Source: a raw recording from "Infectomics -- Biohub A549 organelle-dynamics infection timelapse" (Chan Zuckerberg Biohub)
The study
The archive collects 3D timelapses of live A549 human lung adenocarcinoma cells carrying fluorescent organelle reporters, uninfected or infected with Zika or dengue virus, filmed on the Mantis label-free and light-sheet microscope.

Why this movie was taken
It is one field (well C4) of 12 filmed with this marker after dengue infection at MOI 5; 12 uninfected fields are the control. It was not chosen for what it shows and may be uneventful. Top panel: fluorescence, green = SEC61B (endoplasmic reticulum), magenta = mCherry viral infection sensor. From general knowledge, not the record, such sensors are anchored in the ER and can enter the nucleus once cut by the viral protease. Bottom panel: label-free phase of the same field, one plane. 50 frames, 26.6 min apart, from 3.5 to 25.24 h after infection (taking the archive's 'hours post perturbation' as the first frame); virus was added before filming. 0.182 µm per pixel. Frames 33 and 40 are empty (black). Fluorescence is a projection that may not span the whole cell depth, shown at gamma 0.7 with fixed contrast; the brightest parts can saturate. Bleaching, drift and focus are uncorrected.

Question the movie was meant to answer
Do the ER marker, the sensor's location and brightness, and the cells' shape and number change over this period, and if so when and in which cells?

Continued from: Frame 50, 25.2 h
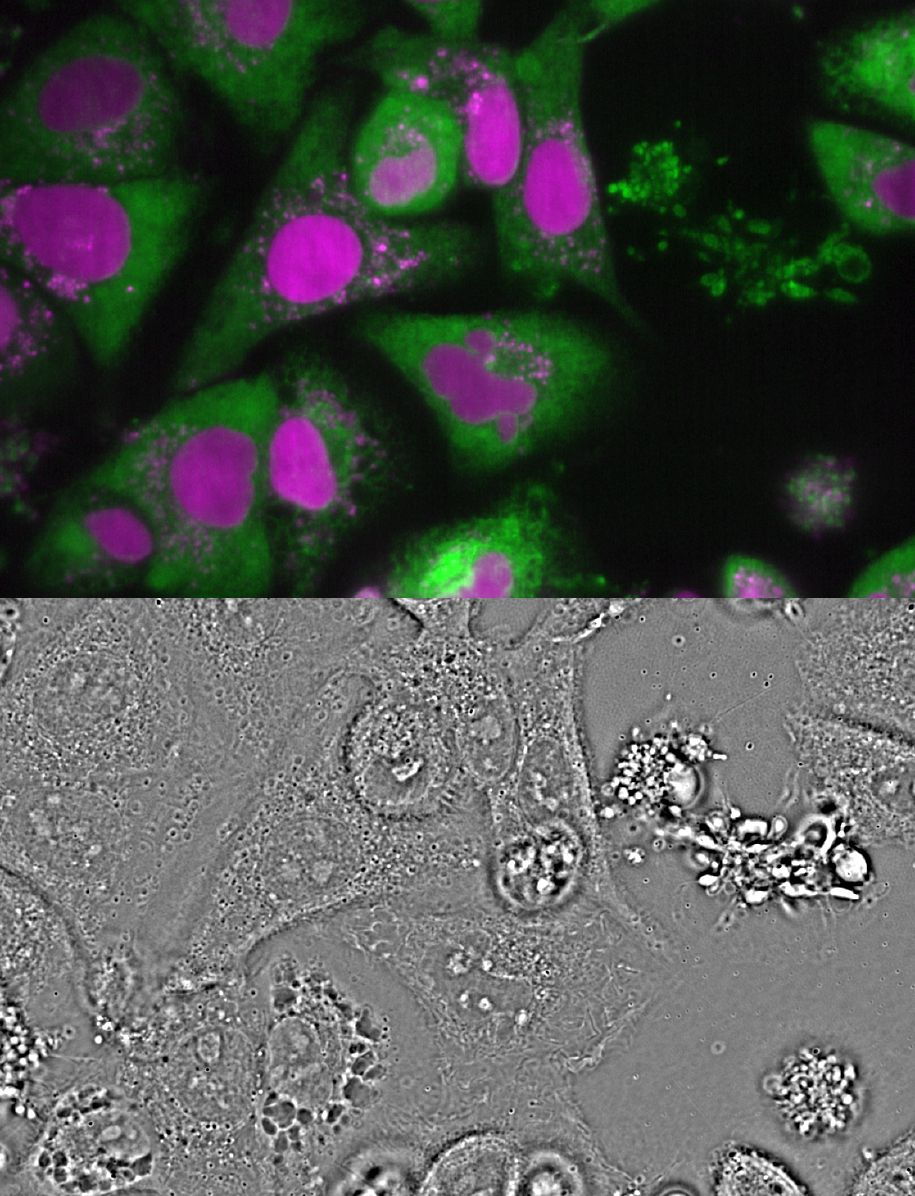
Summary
These A549 cells use a continuous ER and nuclear envelope, marked by SEC61B, to make proteins; dengue is known to replicate on the same membrane. At 3.5 h most nuclei hold little mCherry and much of the sensor sits in perinuclear puncta, which uninfected cells share. Nuclear mCherry is almost flat to 5.3 h, rises from about 6 h, reaches half its peak at about 8–10 h in the clearest cells and peaks or levels off between about 12 and 17 h, below the display limit; the central nucleus lags and climbs until about 21 h. Nuclei in three uninfected fields stay dark throughout, so protease cleavage and nuclear entry are well supported. A published ER-anchored dengue sensor behaved likewise, starting near 8 h and reaching half-maximum near 14 h in other cells and conditions (PMC9640912). One SEC61B-rich, sensor-poor cell divides between 9.3 and 9.7 h, and a sensor-positive lower-left cell probably passes through mitosis at 9.7–11.5 h. Cells then die: the undivided sensor-poor cell (13.7 h), a lower-edge cell (19.0 h, likely), the compact cell (19.5 h) after three blebbing episodes, the two daughters (21.7 and 24.4 h), and the isolated and a left-edge sensor-positive cell (both 23.0 h). Most other sensor-positive cells remain spread at 25.2 h, two with large vacuoles.

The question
Largely answered. The sensor changes clearly: most sensor-positive nuclei brighten between about 6 and 14 h (compare 3.5, 9.3 and 15.9 h), several-fold and at staggered times, while sensor-poor nuclei stay dark; uninfected nuclei do not brighten, which argues against leakage. The ER marker changes less: SEC61B dims to about 55% by 25.2 h against 65–70% in uninfected fields, where bleaching probably dominates, with no sign of the ER brightening reported elsewhere. Fine ER texture changes little except for coarse ER around vacuoles (from 22–23 h) and fragmentation in dying cells. Cell shape and number change through one seen and one probable division, then about seven collapses, mostly after 19 h; the SEC61B-covered area falls from about 79% to 50% of the field, while it rises in the three uninfected fields, where cells divide and none is seen to die. A second field of this well also loses cells late. Two limits remain: wells may differ in more than infection, and infection of sensor-poor cells cannot be read.

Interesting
1. Large vacuoles surround intact nuclei in the right-hand paired cell (from 22.1 h) and a lower-left cell (from 22.6 h); no similar late vacuolation appears in the uninfected fields. These could be swollen ER, as in paraptosis-like stress, or endolysosomes. The vacuoles are clear, their identity is not. An ER-lumen marker with LAMP1 or dextran would distinguish them, alongside dengue NS3 staining.

2. Both initial SEC61B-rich, sensor-poor cells are lost: one dies undivided, the other's two daughters both die. In the well's second field a sensor-poor pair is also hit, at least one of the two fragmenting by 24.4 h. Weak sensor expression may hide infection, or high SEC61B may add ER stress. With so few cells, chance is possible. Tracking death against both reporter levels in infected and control fields, with viral-RNA staining, would test this.

3. The central cell's nucleus repeatedly changes its lobes and partitions, yet gains mCherry late and the cell survives. I am fairly confident it is one folded nucleus, but separate micronuclei are possible, and the cause is unknown. The folds were there at 3.5 h, so late viral damage is unlikely. 3D imaging of lamin and DNA, with uninfected controls, would resolve this.

4. The lower-left cell releases its nuclear mCherry into the cytoplasm at 9.7 h and re-imports it by 11.5 h. This probably records mitosis in a cell where the sensor had already been cut, but the sister was not seen. A wider field or a DNA label would settle it.

